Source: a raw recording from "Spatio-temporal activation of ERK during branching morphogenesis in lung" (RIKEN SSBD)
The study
The authors image ERK activity in embryonic mouse lungs expressing the cytoplasmic FRET biosensor hyBRET-ERK-NES, as an intact lobe or as mesenchyme-free epithelium in Matrigel with FGF1, FGF7 or the MEK inhibitor PD0325901.

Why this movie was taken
It is one of several recordings and the one combining FGF1 (500 ng/mL) with 1 uM PD0325901; MEK is the kinase that activates ERK. The isolated epithelium (E12.5, in Matrigel, both inferred from the paper) is seen in one two-photon plane; its apical side faces the lumen. Left: YFP (FRET) emission, grey, nuclei unlabelled. Right: same field, YFP/CFP ratio, blue (0.70, low ERK activity) through green to red (1.40, high), brightness following fluorescence. Channel identity is inferred. SiR-actin is present but not shown. 68 frames, 1 min apart, 0 to 67 min; 0.499 um/pixel. When FGF1 and inhibitor were added relative to the first frame is unknown. Frames 18 and 49 are black (unavailable). Saturated pixels are grey; colour in dim areas or debris is unreliable, and ratios cannot be compared between movies. Background subtracted, ratio smoothed, downsized, fixed contrast, not registered.

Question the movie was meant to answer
How do ERK activity and tissue shape behave over time in isolated epithelium given FGF1 together with a MEK inhibitor?

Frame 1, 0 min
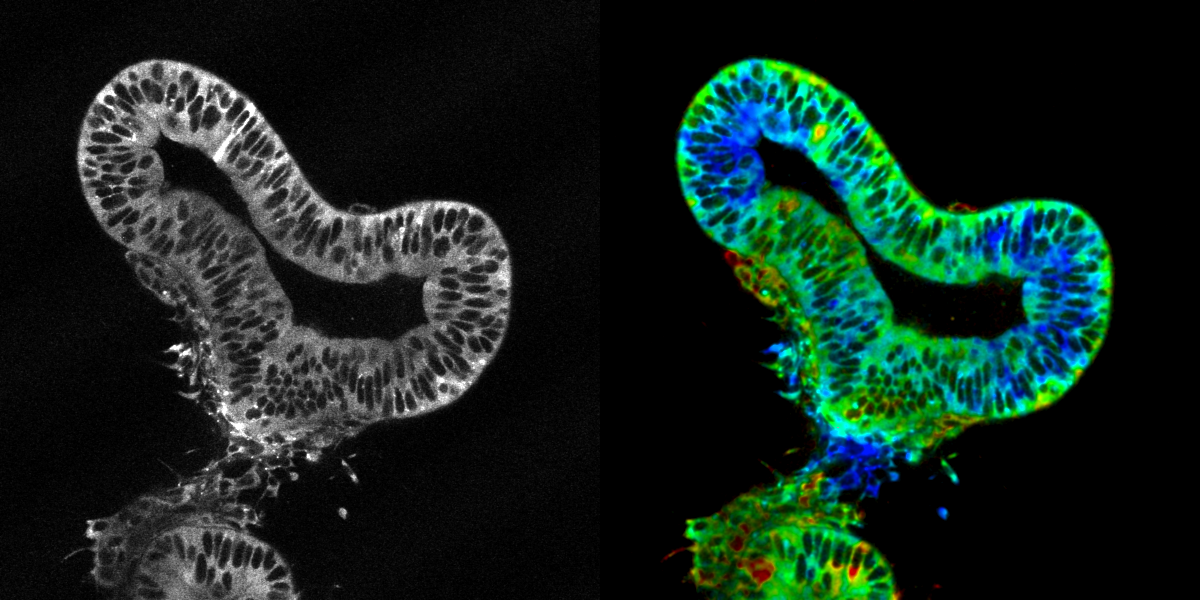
These mouse lung buds are a one-cell-thick, pseudostratified epithelium whose tall cells face a closed lumen with their apical ends and Matrigel with their basal ends. In the intact lung, mesenchymal FGF10 drives branching through FGFR2b. Here FGF1 substitutes for it, feeding the same Ras-Raf-MEK-ERK cascade. PD0325901 locks MEK in an inactive state, so phosphatases should strip ERK of its activating phosphates, and the sensor should follow. The experiment therefore asks whether FGF1 can still raise ERK activity, and reshape the tissue, without MEK. The sensor carries a nuclear export signal, so nuclei appear as dark ovals and the ratio reports cytoplasmic ERK activity, set against phosphatases.

At the start the epithelium is intact, with two rounded lobes joined by a continuous open lumen. ERK activity is uneven: lowest around the rounded ends of both lobes, intermediate along the connecting walls, and somewhat higher along parts of the basal margin. One cell near the lumen stands out with a high ratio. Whether the low regions reflect MEK inhibition or pre-existing pattern cannot be told from one frame, since dosing time is unknown. Loose, protrusive cells, probably leftover mesenchyme, cling to one flank and link to a second epithelial bud, so this explant is not perfectly mesenchyme-free.

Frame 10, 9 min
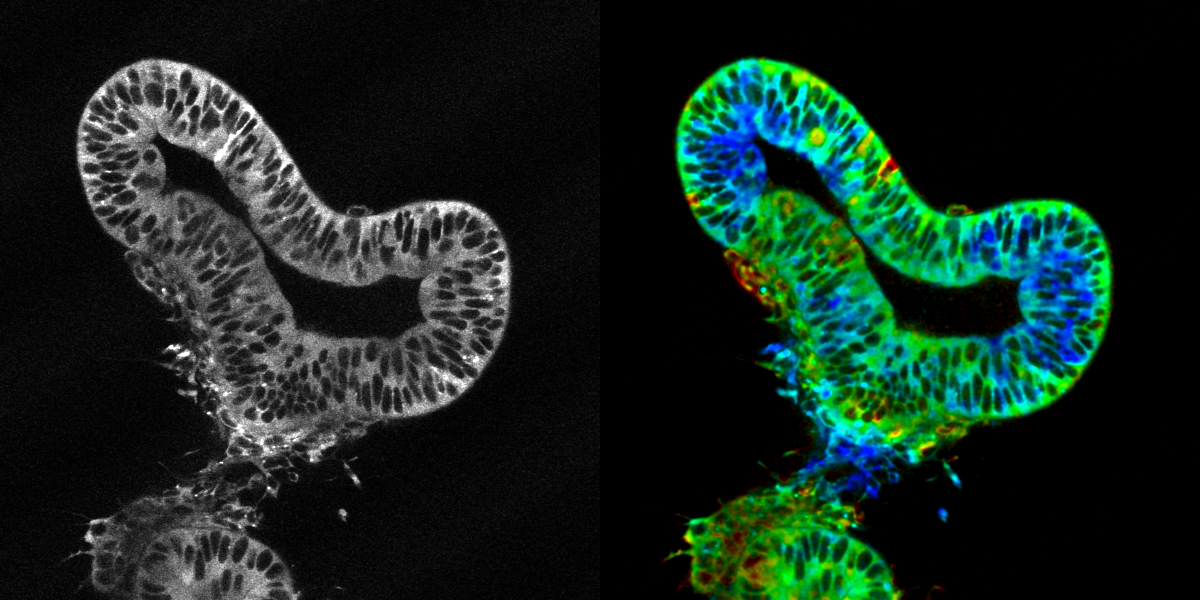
Across most of the epithelium, ERK activity stays near its starting level for these nine minutes, with no tissue-wide rise. Both rounded ends remain lowest, and the low zone in one becomes slightly deeper on its lumen-facing side. That fits MEK held inactive while phosphatases act, although a pre-existing pattern is not excluded. The wall and lumen barely change shape, as expected over so short a time.

The exceptions are single cells or small groups. The high-ratio cell near the lumen peaks at about 2 to 5 min, then falls to a more moderate level. A second cell, on the basal side of the same connecting wall, rises sharply at 8 to 9 min, while a small patch a few cells away reaches only a modest high over the same minutes. No wave spreads from either. The first cell is compact and its cytoplasmic sensor fills it without a dark nucleus, as after nuclear envelope breakdown, so it is probably mitotic: dividing cells here round up apically, and in zebrafish a related ERK FRET sensor still lights up at mitotic entry when MEK is inhibited, pointing to Cdk1 [PMC6337290]. The basal cell surrounds a dark nucleus and fits that less well; local escape from inhibition or cell stress is possible.

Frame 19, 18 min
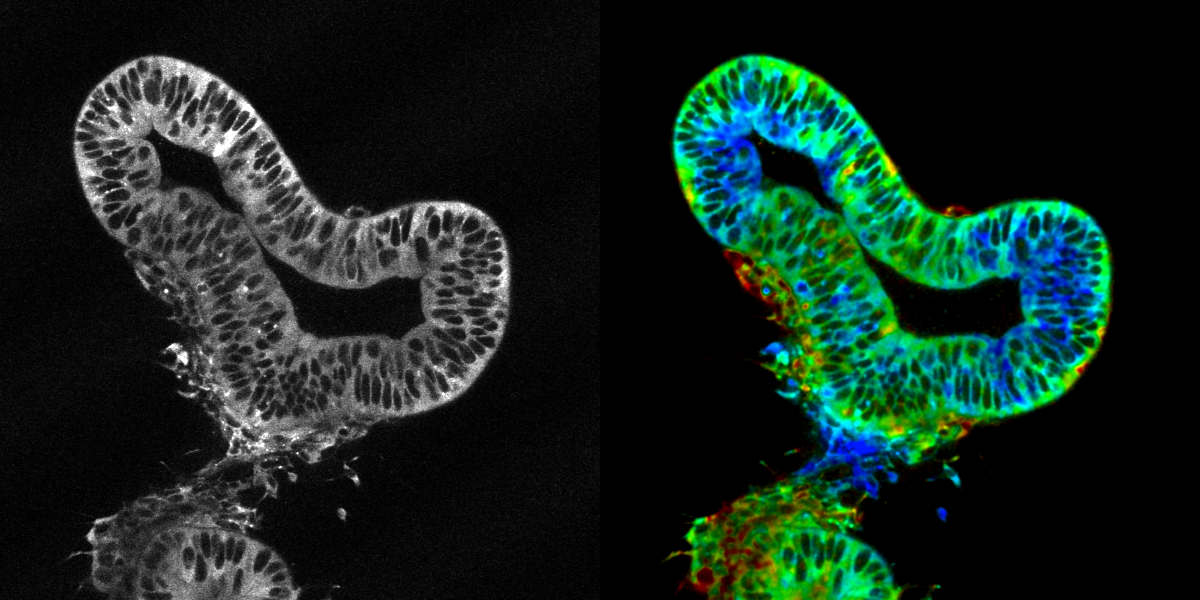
The epithelium as a whole holds its ERK activity steady, and both rounded ends stay lowest, so FGF1 still produces no tissue-wide rise. The single-cell highs come and go. The basal cell on the connecting wall stays high until about 15 min, then fades by 18 min. A third spot, on the outer basal edge of one lobe, is moderately high from about 12 min, turns sharply high at 16 min and is still raised at 18 min. Slender cells near the lumen in the connecting wall begin a slow, modest rise from about 13 min. None recruits a spreading band of neighbours. Such elevations could be residual MEK-ERK pulses that phosphatases terminate, though stress or small cells shifting through the plane could look similar.

The cell near the lumen is a filled disc at 9 min, becomes a ring around a lower-ratio centre at 12 min, and blends with its neighbours by 16 to 18 min. A small dark oval that excludes the cytoplasmic sensor appears inside it from about 12 min and is clearer by 18 min, as if a nucleus were re-forming while the ratio falls. That strengthens the case for mitotic exit, with Cdk1 activity ending, but no daughter pair is visible, so movement through the plane remains possible.

The outer wall keeps its shape, while the slit joining the two lumens narrows and looks almost closed in this plane by 16 to 18 min. Opposing apical surfaces may be meeting, or the plane may be shifting.

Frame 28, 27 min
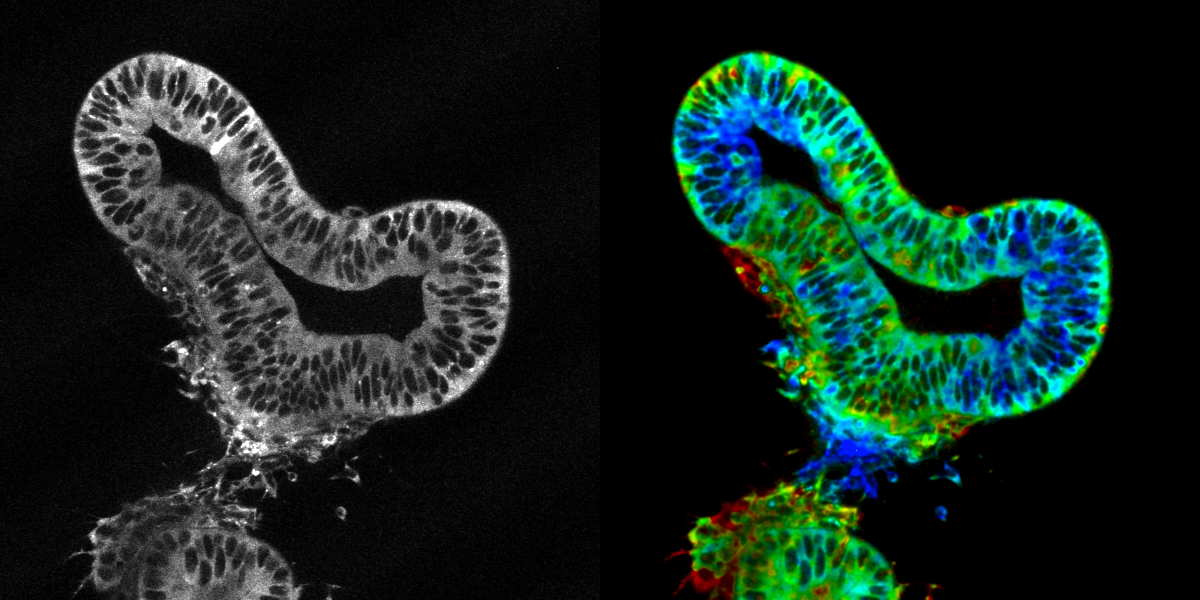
The epithelium still gives no tissue-wide ERK response to FGF1, and both rounded ends keep the lowest activity. Single cells and small groups keep rising and falling.

At the lumen corner in the lower connecting wall, an apical signal tightens into a compact spot, peaks at about 21 to 22 min and fades by 26 to 27 min. On the opposite wall, two cells or small groups are strongest at about 20 to 24 min, then weaken without disappearing. The spot on the outer basal edge of one lobe reaches its strongest at 20 to 21 min and then drops over the next few minutes, so it stayed raised, with fluctuations, for about ten minutes.

None recruits a lasting band of neighbours. Scattered rises of minutes suit residual MEK-ERK pulses cut short by phosphatases. Mitotic Cdk1 could explain the compact apical spot, but no division is resolved, and cell stress or movement through the plane remains possible.

The outer wall holds its shape. The slit between the two lumens, almost closed at 18 to 24 min, is open again by 26 to 27 min. A reversal this quick looks more like a shifting optical plane than apical surfaces fusing.

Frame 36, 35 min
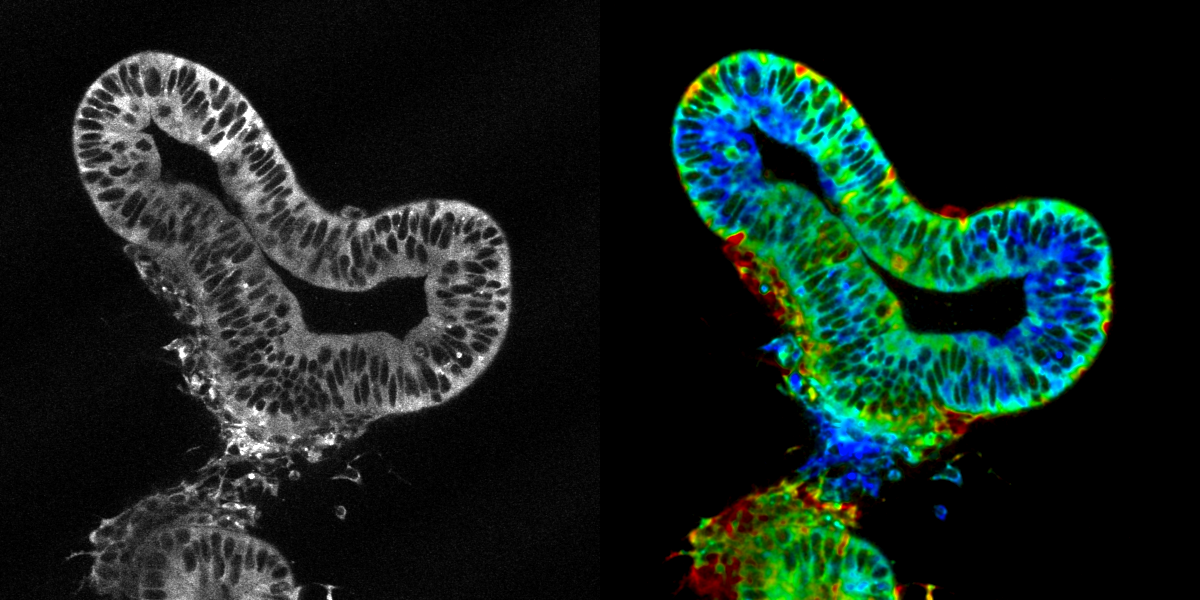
The epithelium still mounts no tissue-wide ERK response to FGF1, and both rounded ends stay lowest, but more high-ratio spots now appear along its basal margin. On the outer connecting wall, small basal spots emerge around 30 to 31 min and remain through 35 min. A wedge beside the clinging loose cells becomes sharply high at 31 min and also persists, while further spots appear along the basal edges of both lobes by 34 to 35 min. These last longer than a flicker, so "brief" does not describe all the rises.

FGF1 reaches cells from the Matrigel, so residual basal receptor signalling could contribute. Whole cells do not clearly follow, however, so thin basal processes, attached cells or unreliable edge ratios are alternatives.

Nearer the lumen, one slender cell brightens at 30 to 32 min, then weakens. A compact cell stays moderately high throughout; it may be mitotic, but no division is visible. The outer wall barely changes shape, while the slit between the lumens narrows again and is a faint line by 34 to 35 min.

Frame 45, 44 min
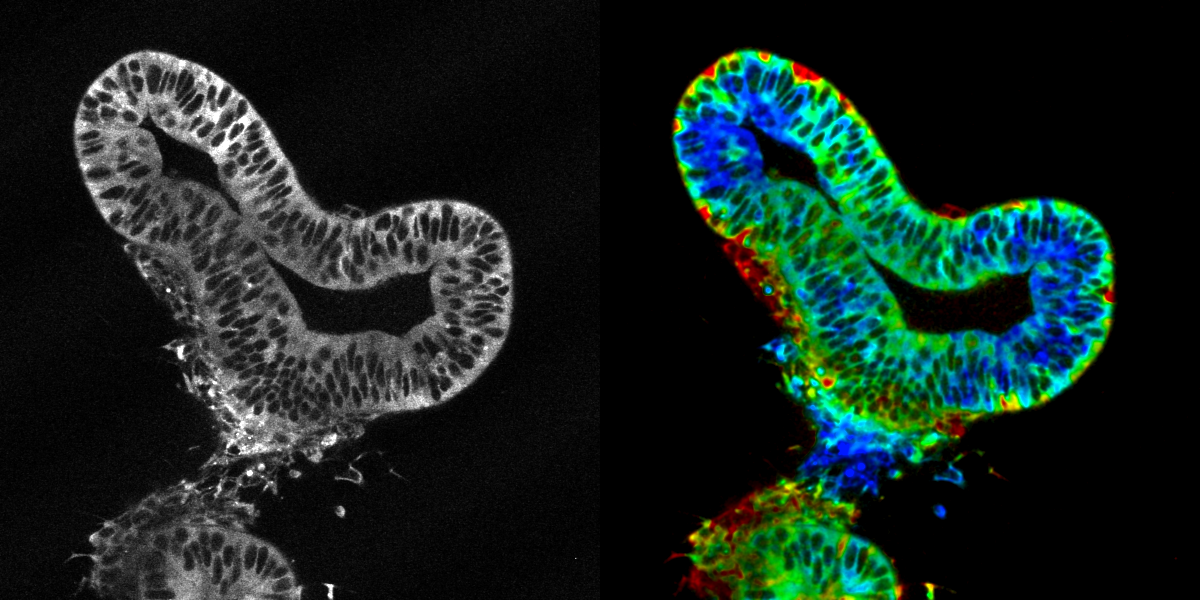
The epithelium still gives no tissue-wide ERK response to FGF1, but the contrast across its thickness sharpens. Along the curved ends of both lobes, the basal margin becomes more strongly and extensively high: high ratios occupy about 13% of the outermost few micrometres near 34 min and about 27% by 44 min, while the lumen-facing cytoplasm stays lowest. The spots on the basal edge of one lobe widen into patches by 40 to 44 min. Others emerge from about 40 to 42 min beside the loose-cell wedge and along the lower edge of the other lobe.

Because FGF1 comes from the Matrigel side, this could be basal receptor signalling leaking past the inhibitor, but diffusion should share active ERK along each cell. A simple edge error is less likely than it seemed, because the margin is bright and the equally exposed lumen-facing edge does not rise. Local sensor state, stress or a background error peculiar to the outer side remain plausible.

Spots on the outer connecting wall mostly fade by 40 to 44 min. The compact cell near the lumen fades by about 36 min, and a slender one on the same wall peaks near 36 to 38 min, then weakens; neither visibly divides or recruits neighbours. The slit between the lumens closes in this plane from about 36 min, while the outline of the lobes barely changes.

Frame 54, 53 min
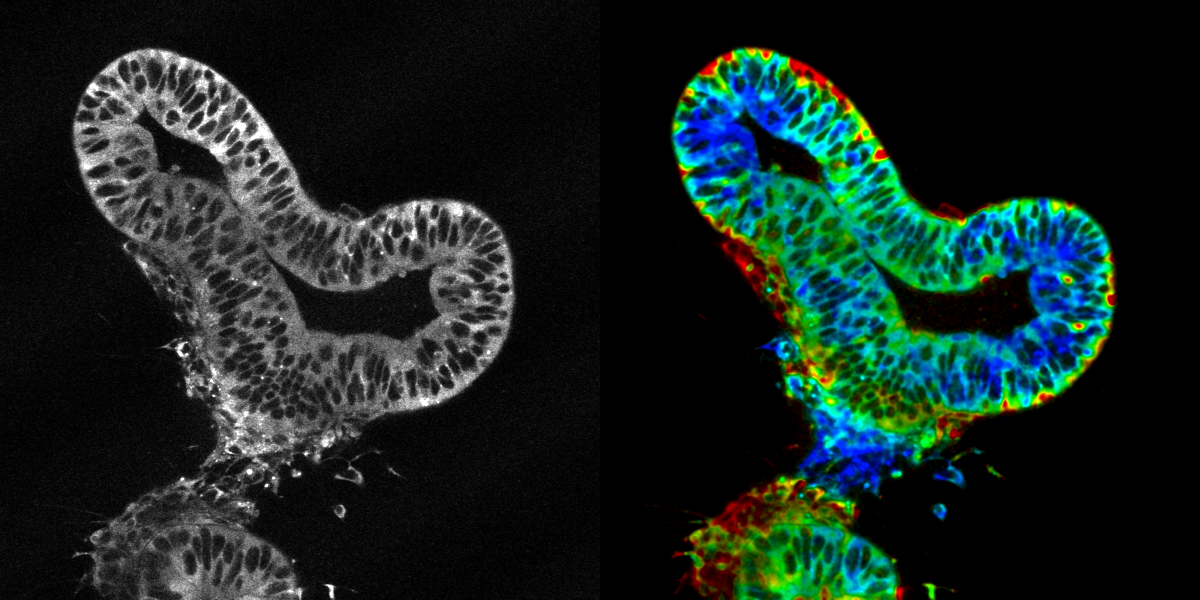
The epithelium still gives no tissue-wide ERK response to FGF1, while the basal high zone keeps spreading to about 37% of the outermost few micrometres. Patches along one lobe's basal edge extend toward the outer connecting wall, where a compact spot is sharply high by 52 min, so the fading there did not last. More dots line both rounded ends, yet the lumen-facing cytoplasm of these ends stays lowest. A focus under the other lobe peaks around 50 to 52 min and shrinks by 53 min, so the margin remains patchy. Residual basal signalling, stress or a local sensor effect still fit better than a simple edge error, since the lumen-facing edge does not rise in the same way.

Inside one low-ratio end, two small slender profiles brighten from about 50 min: one is high at 52 to 53 min, and a second, some cells away, turns high at 53 min. Their neighbours do not follow, so these may be single cells escaping inhibition or under stress.

A small rounded body now projects into one lumen, faint at first and distinct by about 46 to 49 min, as though also coming into focus. On the wall of the other lumen, an apical focus turns high around 49 min, and a small low-ratio bead sits close by from about 51 min. These are possibly apical blebs or extruding cells, but neither is resolved. Overall wall and lumen shape barely change.

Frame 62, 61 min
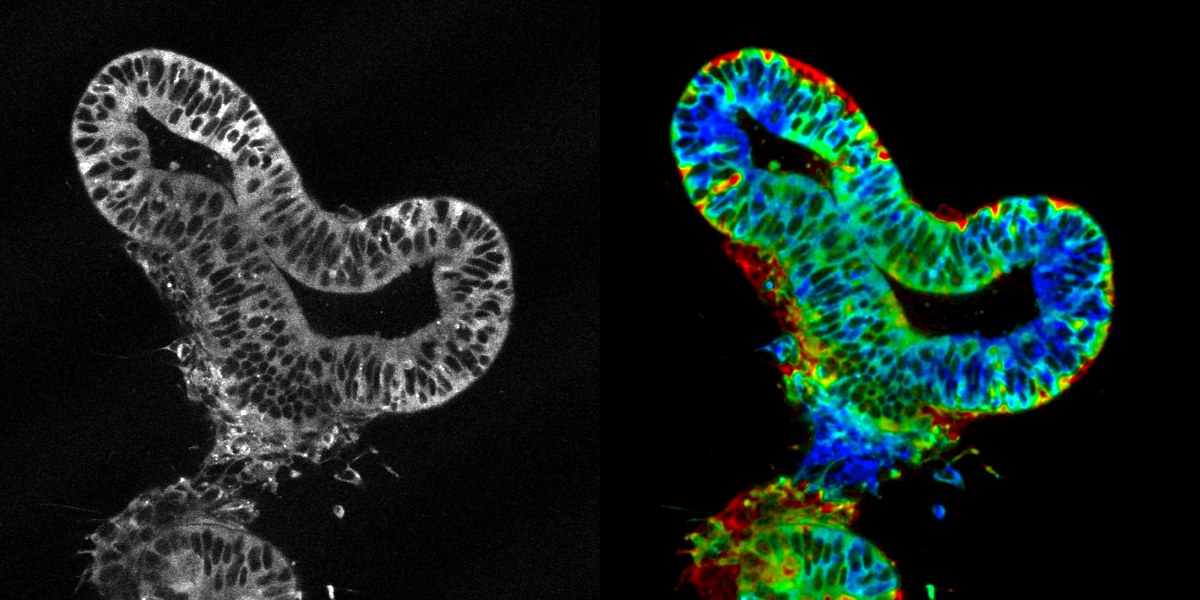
The epithelium still shows no tissue-wide ERK response to FGF1. Its basal high zone continues to consolidate: patches on one lobe's outer edge merge into a nearly continuous band, and the basal groove between the lobes gains a sharp, persistent focus that spreads onto the other lobe's shoulder by 61 min. Overall, though, the share of the margin that is high now grows little, to about 40%. The lumen-facing cytoplasm of both ends stays lowest.

In the lower wall, a few slender cells carry moderately high ratio inward from the margin from about 57 to 61 min. In the first lobe's flank, a slender cell body becomes visible from about 54 to 56 min and is sharply high by 61 min. Edge error cannot readily explain signals this deep in the wall. Residual MEK-ERK signalling or cell stress would fit better, while most of the margin remains ambiguous.

Of the two slender profiles in the other lobe's end, one fades by about 58 min; the second stays high until about 56 to 57 min and is only weakly raised by 61 min. The apical focus weakens but flickers on. None recruits neighbours. The small body in the lumen persists, detached or still tethered out of plane.

That lobe's lumen looks longer toward the connecting wall, but nuclear profiles and the second bud change too, so focal drift is as likely as lumen expansion.

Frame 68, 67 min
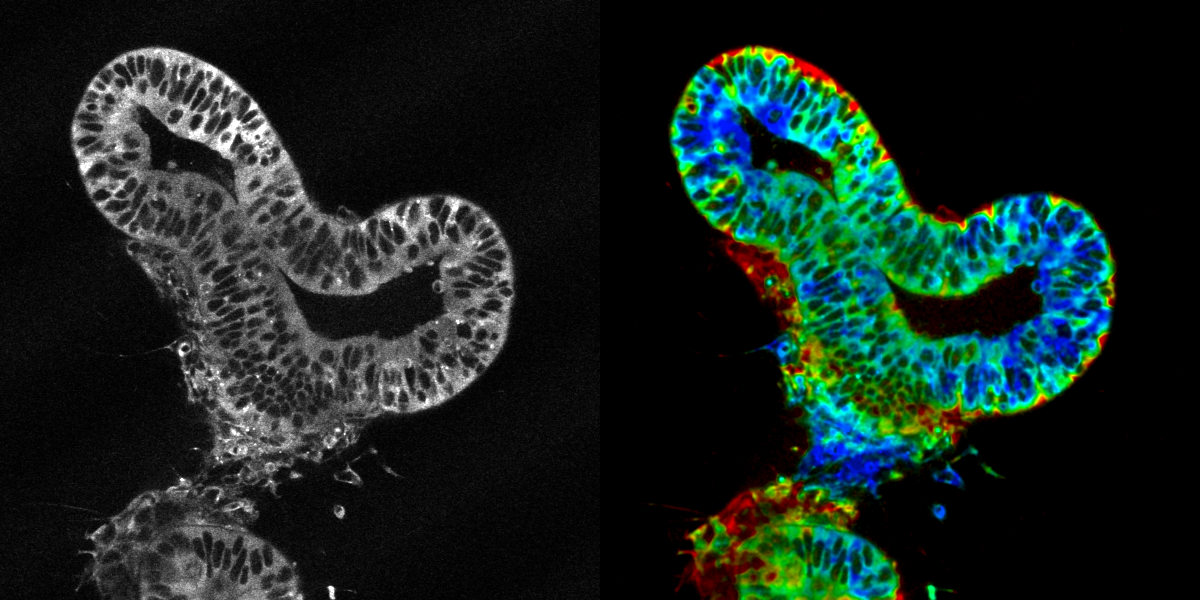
The epithelium ends the recording without a tissue-wide ERK response to FGF1, as expected if MEK stays blocked. In the study's recording with FGF1 alone, two of three rounded tips raised ERK activity through the whole wall between about 30 and 50 min, so a response of that kind is missing here. The third tip there stayed low, however, and dosing times are unknown in both, so one explant of each cannot prove that the block is the cause. The lumen-facing cytoplasm of both rounded ends remains lowest, though in the second lobe this zone becomes patchier, as intermediate cells show between low ones.

The basal high zone stops consolidating. The first lobe's outer band and the groove focus persist, while other margins stay dotted or recede and the slender high cell in the first lobe's flank fades. In the connecting wall near that lobe, small spots rise around 63 to 64 min and fluctuate through 67 min without recruiting neighbours.

At the second lobe's end, a small, low-ratio vesicle-like body about 6 um across bulges into the lumen from about 64 min and remains attached, probably an apical bleb or early extrusion. High ERK activity therefore does not mark every such body. Overall tissue shape barely changes, but an hour is short for judging branching.

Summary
The lung epithelium is a one-cell-thick wall with its apical side on a lumen and its basal side on Matrigel. FGF1 normally activates ERK through FGFR, Ras, Raf and MEK. PD0325901 blocks MEK, so phosphatases should keep ERK activity low. The sensor reports this balance in the cytoplasm.

From 0 to 67 min, the tissue shows no general rise; the typical ratio drifts down slightly, from about 0.95 to 0.92. Lumen-facing cytoplasm at both rounded ends stays lowest, and low ratios come to cover more of the second lobe.

Single cells or small groups rise for minutes throughout, without recruiting neighbours. From about 30 min, basal spots appear. High ratios then occupy about 13% of the outermost few micrometres at 34 min, 27% at 44 min and nearly 40% from 56 min, after which growth stops. On the first lobe they form a nearly continuous band by 61 min.

The lobes keep their outline. The lumen sections shrink by about a fifth in the first half hour. The slit joining them nearly closes at 16 to 24 min, reopens by 27 min, and stays closed from about 36 min; that reversal suggests a shifting plane at least in part.

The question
Partly answered. With FGF1 and the MEK inhibitor, ERK activity stays level or falls slightly through most of the wall, with no tissue-wide rise or travelling wave (0, 18, 35, 53 and 67 min). The exceptions are isolated cells and the growing basal zone (35, 53 and 67 min), whose ratio may not reflect ERK. The epithelium forms no new branch and largely keeps its shape.

The study's recording with FGF1 alone gives a contrast: there, two of three rounded tips raise ERK activity through the full wall thickness between about 30 and 50 min, while the third stays low. Neither end responds that way here, which suits a requirement for MEK. It is not proof: each condition is one explant, absolute ratios cannot be compared, dosing times are unknown, one tip failed to respond even without inhibitor, and one hour is short for branching. The low ends already exist at 0 min, so the inhibitor need not have created them.

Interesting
1. The basal margin gains a high ratio while adjacent cytoplasm stays low (35 to 67 min). It grows on differently oriented edges, which argues against a fixed channel offset, and the lumen-facing edge mostly stays low, which argues against a simple thin-edge error. The dim loose cells outside rise too. With FGF1 alone, the tip that never responds also gains a high basal margin over a low interior, from about 50 to 70 min, so this feature is not peculiar to the inhibitor. It could be basal signalling, stress or a sensor effect on the outer side; confidence in ERK activity is low. Test with a phosphorylation-dead sensor, phospho-ERK staining and a higher inhibitor dose.

2. Isolated cells pulse without spreading (for example 2 to 5 and 16 to 21 min). The first lacks a dark nucleus while high and regains a nucleus-like oval as it falls, from about 12 min, which suits mitosis with Cdk1 phosphorylating the sensor; a related sensor keeps such mitotic signals under MEK inhibition in zebrafish [PMC6337290]. Others could be escaping inhibition. Confidence is moderate that the first is mitotic, low for the rest. Test with a chromatin marker, z-stacks and a Cdk1 inhibitor.

3. Small bodies appear in the lumens (distinct from 46 to 49 and from 64 min), one low-ratio and attached. They may be apical blebs or early extrusion, perhaps reflecting lost survival signalling. Confidence is high that they appear, low for their identity. Test with a caspase reporter and a membrane marker, with FGF1-only explants imaged the same way.

